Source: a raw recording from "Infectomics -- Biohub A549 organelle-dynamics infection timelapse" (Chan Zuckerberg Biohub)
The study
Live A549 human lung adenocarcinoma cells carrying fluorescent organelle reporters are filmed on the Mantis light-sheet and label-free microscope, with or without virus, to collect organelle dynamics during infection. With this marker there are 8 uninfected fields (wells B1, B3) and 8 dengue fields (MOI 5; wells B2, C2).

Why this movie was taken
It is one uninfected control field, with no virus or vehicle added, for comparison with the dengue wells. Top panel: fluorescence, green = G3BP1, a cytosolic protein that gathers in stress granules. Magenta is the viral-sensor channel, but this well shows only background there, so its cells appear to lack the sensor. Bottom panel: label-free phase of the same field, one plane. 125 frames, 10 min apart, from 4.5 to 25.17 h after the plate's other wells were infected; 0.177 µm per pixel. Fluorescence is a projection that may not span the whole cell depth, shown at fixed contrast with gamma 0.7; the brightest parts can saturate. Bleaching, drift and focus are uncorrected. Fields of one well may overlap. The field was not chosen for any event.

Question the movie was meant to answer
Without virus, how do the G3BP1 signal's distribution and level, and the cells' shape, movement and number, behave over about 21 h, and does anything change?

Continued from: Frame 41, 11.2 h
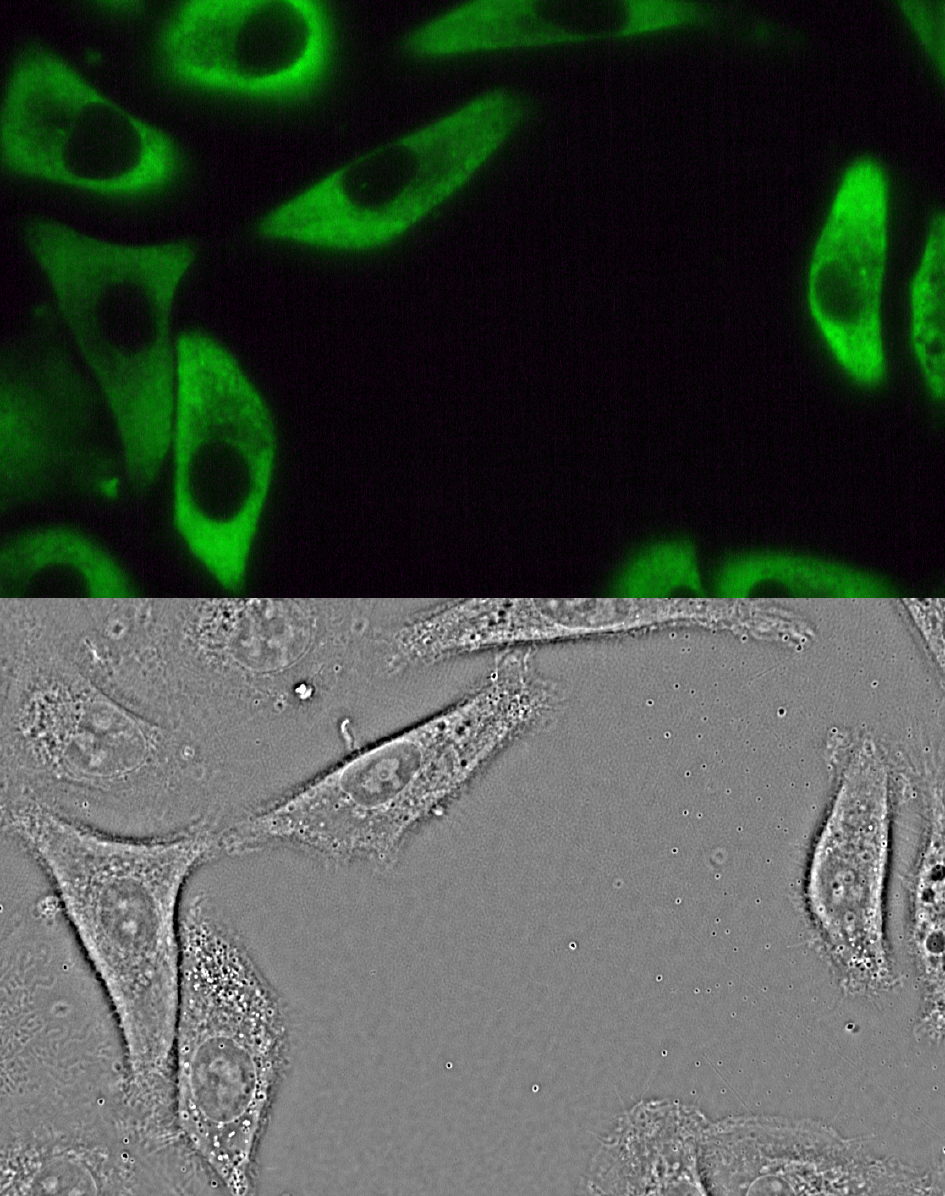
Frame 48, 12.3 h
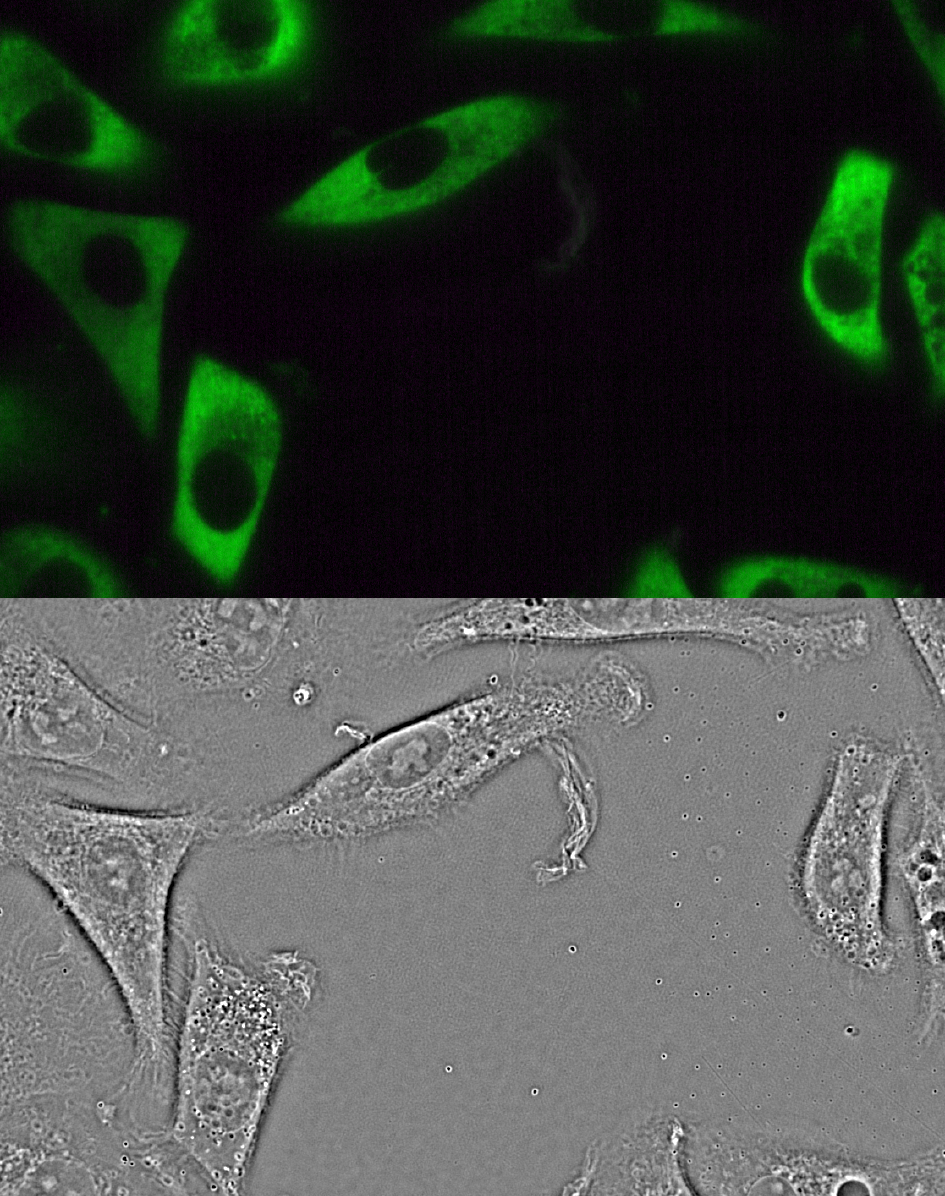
The lower-left neighbours are moving apart. The dimmer cell releases its lower end, which shortens toward the body by 12.3 h while its nucleus and two-cornered front advance. This fits pulling between front anchors followed by rear detachment, reversing the earlier lengthening. The vesicle-filled cell ruffles repeatedly from its free flank, strongly at 11.8 h and again at 12.2 h, then near its upper corner at 12.3 h. Fine fibres span the gap, probably remnants of adhesion.

The spindle-shaped cell pushes a ruffled lamella past its neighbour from 11.8 h and keeps extending, while the upper-edge cell also lengthens, so their proximity stops neither. The curled strand beside the spindle-shaped cell at 12.3 h is probably drifting debris: it appears within one interval and shows faintly in both channels.

The spindle-shaped cell's nuclear speck again becomes a notch joined to the cytoplasm, as it did at 7.7–8.0 h. The same fold seen at changing angles or depths explains this better than a granule does. G3BP1 remains dispersed, and no cell visibly divides or dies.

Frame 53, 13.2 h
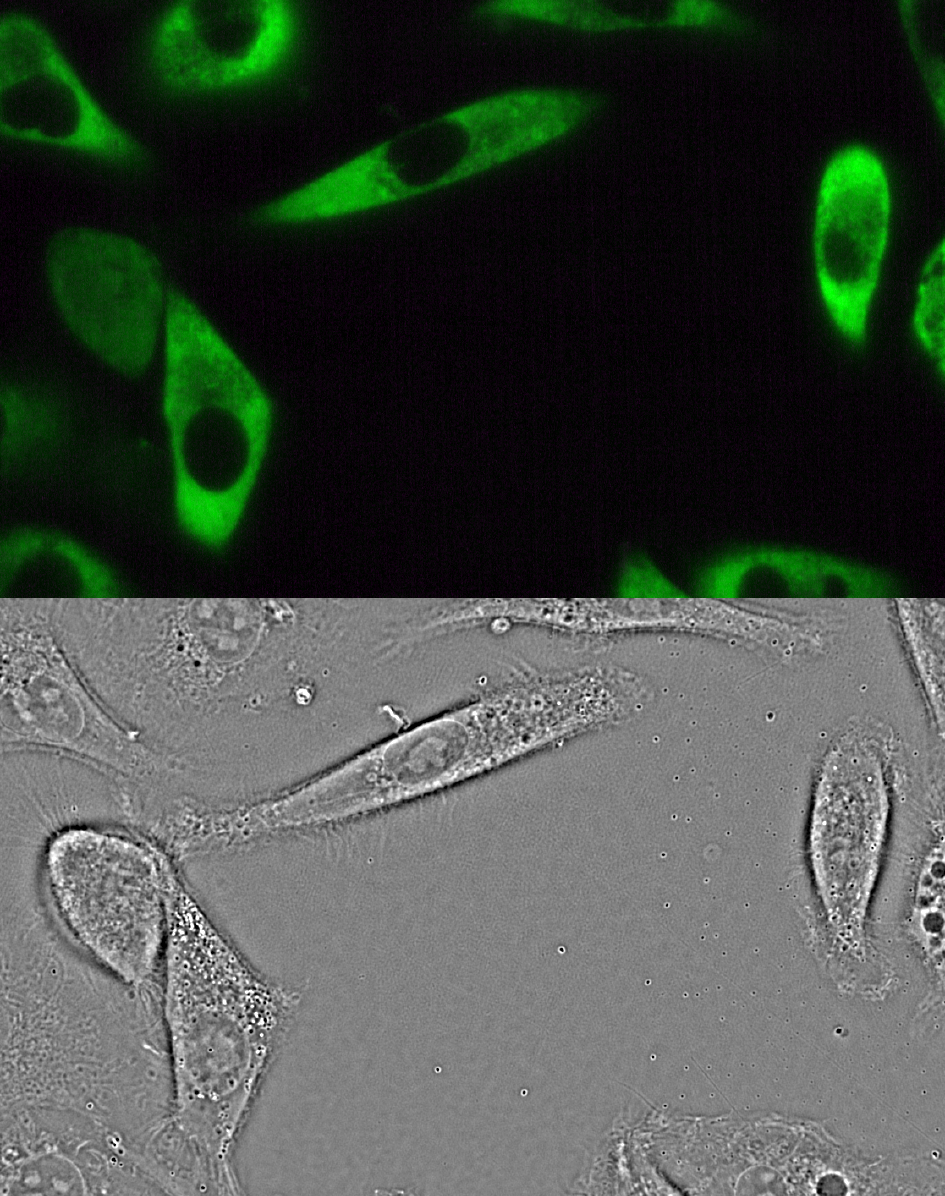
The dimmer lower-left cell enters mitosis. Its lower tail draws in while the nucleus still excludes G3BP1 at 12.8 h. By 13.0 h G3BP1 has filled that space, so the nuclear envelope probably became permeable within about 10 min. The corners then pull in, and by 13.2 h the cell is a compact oval with faint darker patches, probably chromosomes, and no granules. Its earlier tail shortening, which I read as migratory rear release, may therefore have been partly premitotic retraction.

My view that the two neighbours were moving apart no longer holds: the vesicle-filled cell extends its upper tip until it meets the rounding cell. The spindle-shaped cell lengthens at both ends, its trailing process reaching the same junction. The right-hand vesicle-rich cell narrows to an oval but keeps its nuclear void, so it remains in interphase.

The curled strand jumps to the far side of the spindle-shaped cell by 12.7 h and then vanishes, confirming drifting debris. G3BP1 stays dispersed across the field.

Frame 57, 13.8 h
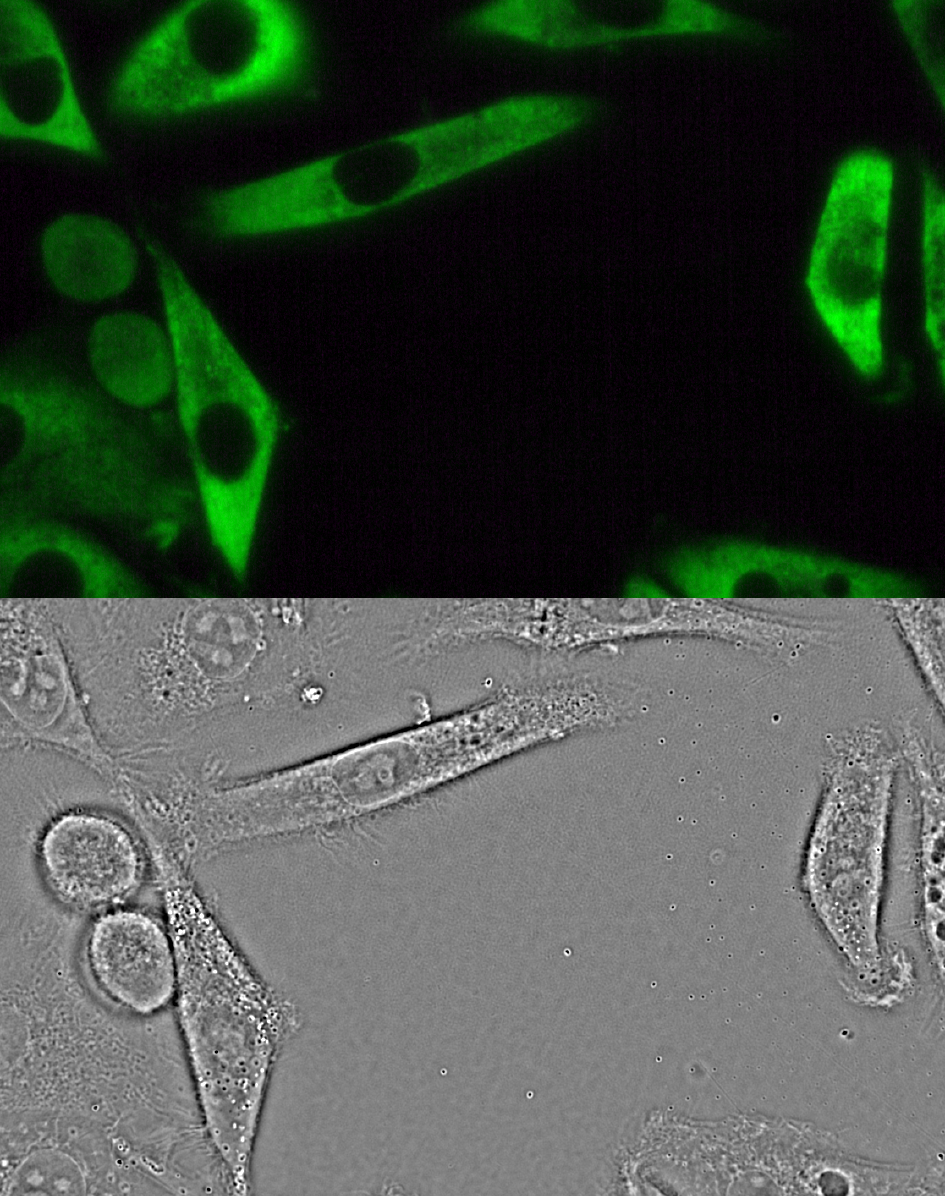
The dimmer lower-left cell completes its division, confirming the mitosis read at 13.2 h. At 13.3 h a short dark bar lies inside it, probably the metaphase plate excluding G3BP1. By 13.5 h a furrow pinches the cell into upper and lower lobes, along an axis roughly perpendicular to that bar, as expected when an actomyosin ring closes between separating chromosomes. The bodies look separate by 13.7 h, with a dark patch in the lower one that is probably chromatin. From the entry of G3BP1 into the nuclear space at 13.0 h to furrowing therefore takes about 30 min. Both daughters are still round at 13.8 h, without clear nuclear voids, so nuclear rebuilding and respreading are not yet evident.

Their vesicle-filled neighbour keeps its contact and tapers at both ends. The spindle-shaped cell broadens its trailing process into a lamella, while the right-hand vesicle-rich cell ruffles first on its flank, then at its lower tip. G3BP1 stays dispersed; the flat left-hand cell's flickering signal probably reflects focus.

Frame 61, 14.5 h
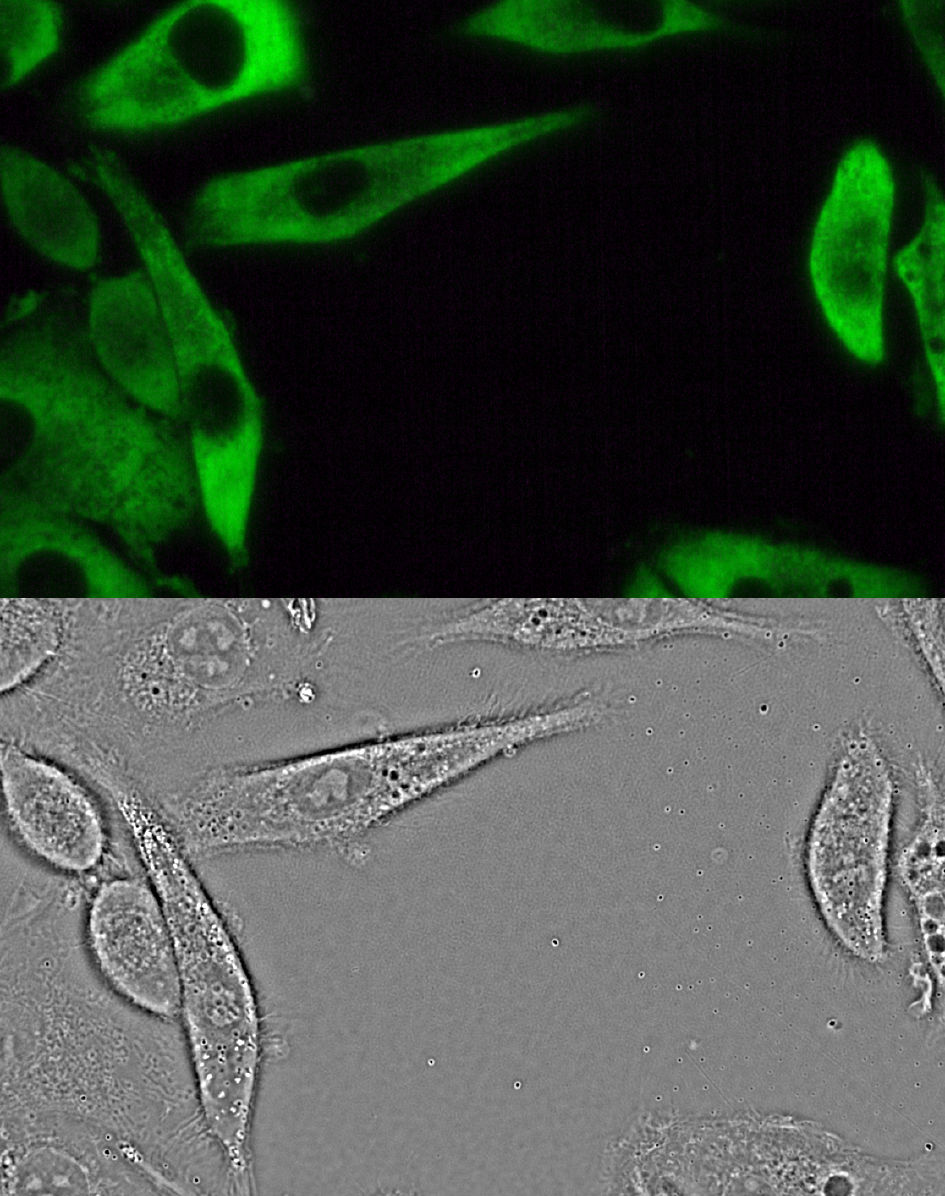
The two daughters from the 13.5 h division begin to respread, more slowly than the earlier pair, which had flattened by 8.5 h, about 30 min after separating. They change from round at 13.8 h to oval by 14.0 h and tapered by 14.3 h, probably pulling on new adhesions at their ends. The upper one moves away from its sister. Each develops a faint central dimming in G3BP1, consistent with a nucleus re-forming, but their thickness may hide a clear void.

The cell in the upper left corner withdraws its lower tip by 14.0 h and becomes a smooth dome by 14.5 h. No nuclear void shows in the visible part, so it may be entering mitosis, or its nucleus may simply have left view.

The vesicle-filled cell narrows and extends a fringed tip alongside the upper daughter, while the spindle-shaped cell tapers its front. The right-hand cell loses its ruffles. The paler nuclear voids at 14.5 h coincide with a sharper flat cell, suggesting a focus shift rather than envelope breakdown. No granules form.

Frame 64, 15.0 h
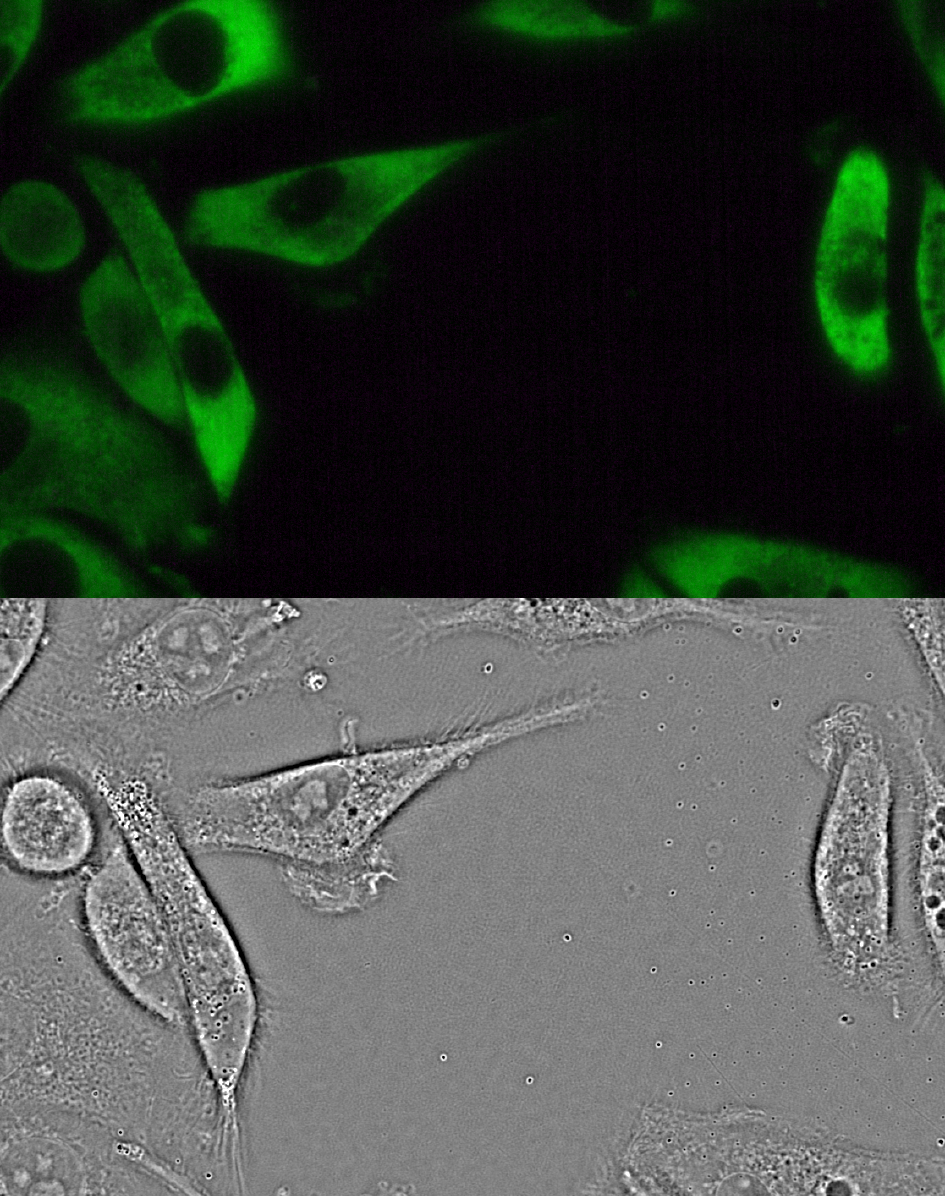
The two daughters from the 13.5 h division now behave differently: the lower one keeps respreading while the upper one rounds up again. The lower daughter tapers, puts out a fringed upper tip and shows a clearer central dimming in G3BP1, which supports a re-formed nucleus. The upper daughter shortens from 14.7 h and is nearly circular by 15.0 h, so the tapering I read as respreading did not hold. Its new adhesions probably gave way under cortical tension; early detachment is possible, but it shows no blebbing or fragmentation.

The spindle-shaped cell opens a second front. A small flank protrusion at 14.5 h grows into a broad ruffled lamella by 15.0 h, and the body bulges toward it while the old front thins. The vesicle-filled cell draws in its lower tip, leaving retraction fibres, and the right-hand cell regains ruffles at its upper end.

Nuclear voids are dark again by 15.0 h, supporting the focus explanation, and G3BP1 remains dispersed.

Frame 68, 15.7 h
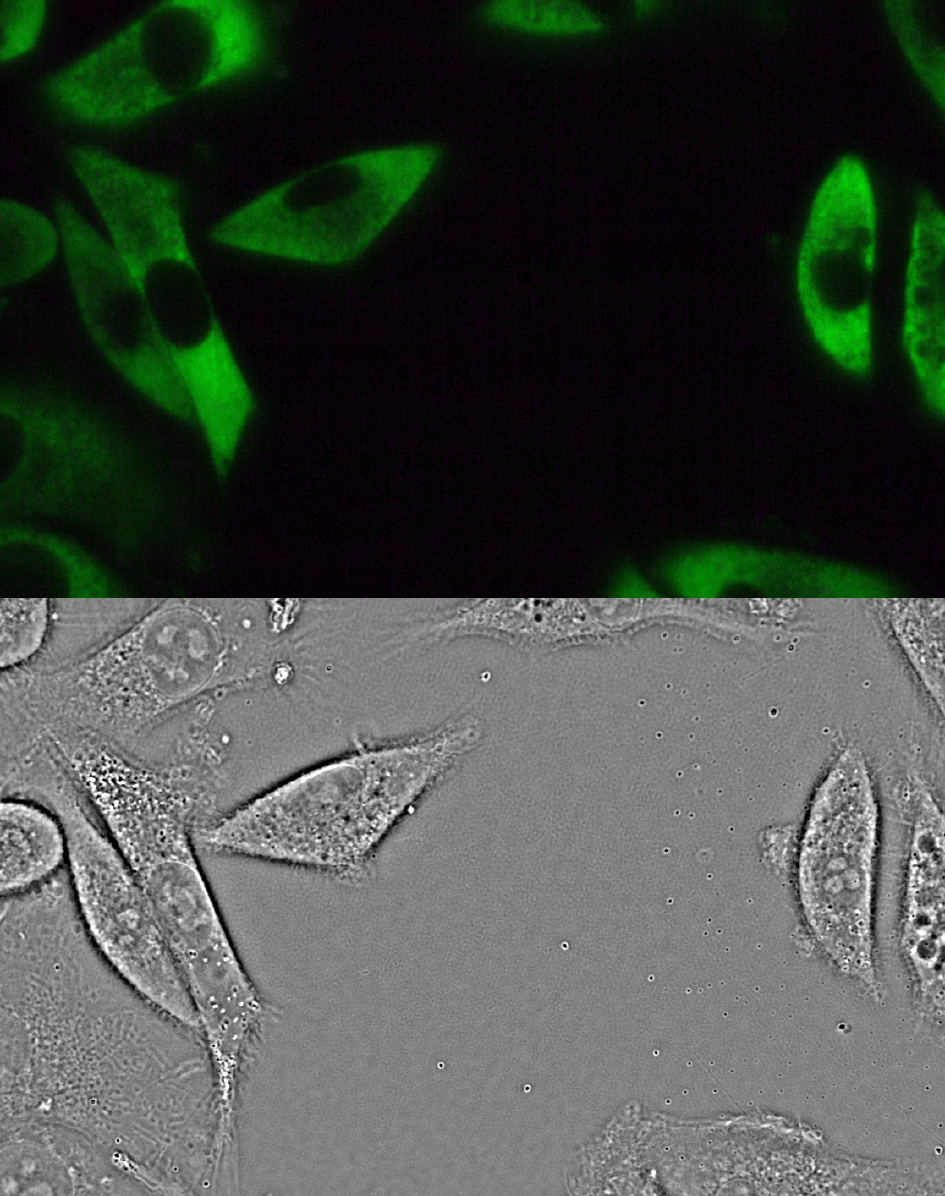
The spindle-shaped cell pulls itself in, so its switch to a second front does not last. Its long process shortens to a blunt tip on retraction fibres by 15.2 h, while the flank ruffle shrinks and is gone by 15.3 h. The cell is then a compact lozenge, probably because contractility outpaced adhesion at both fronts. Its nuclear void persists, so this is not mitosis, and a small ruffle has returned at the tip by 15.7 h.

The lower daughter clearly re-enters interphase: it lengthens along its vesicle-filled neighbour and now shows nucleoli and a distinct G3BP1-free nucleus. Its sister stays smooth and round as it shifts out of view, so its fate remains open.

The vesicle-filled neighbour widens its upper end into a ruffled lamella while its nucleus moves that way, consistent with migration toward the new front. Fine G3BP1 grains there probably reflect cytoplasm squeezed between vesicles, although small condensates are possible. The right-hand cell moves its ruffling from its ends to its flank. G3BP1 otherwise stays dispersed.

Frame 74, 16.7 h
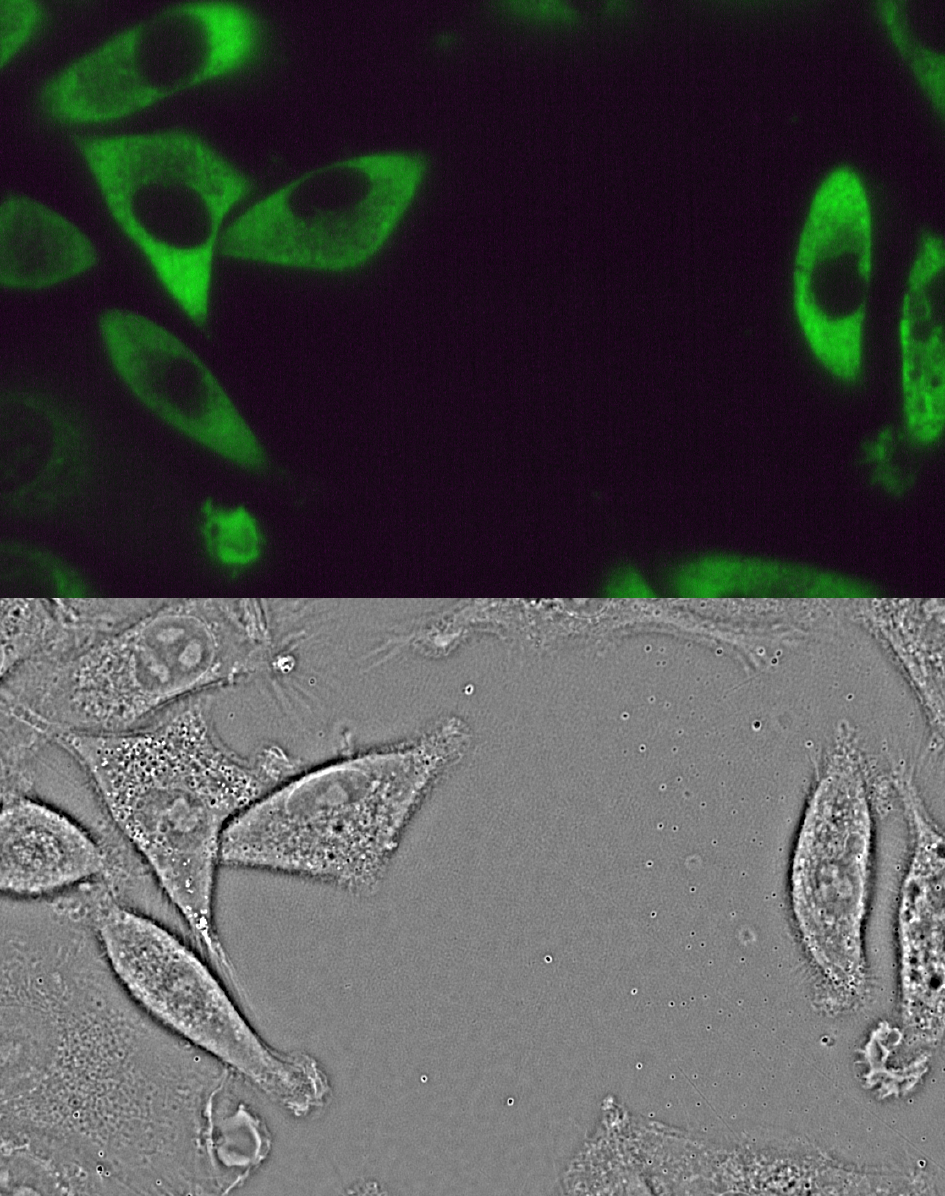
The lower daughter and its vesicle-filled neighbour slide past each other in opposite directions, each pulling up its rear. The daughter builds a ruffled front at its lower end from 16.0 h, while its long upper tail thins and then retracts between 16.3 and 16.5 h. Its G3BP1 dims during stretching and brightens after recoil, as expected if cytoplasmic thickness sets the signal. The vesicle-filled cell draws in its lower end and spreads its upper end into a broad lamella, with its nucleus following, until it meets the spindle-shaped cell.

The upper daughter tapers to a point with a faint nuclear dimming by 16.7 h, so it is respreading after a delay, which argues against early death.

A G3BP1-bright, folded body about 9 µm wide appears at the flat cell's margin at 16.7 h. It may be a curled ruffle, since small specks flickered there earlier, or a cell fragment; it is far too large for a stress granule. The viral-sensor channel brightens even in cell-free areas, so this is background. G3BP1 otherwise stays dispersed.

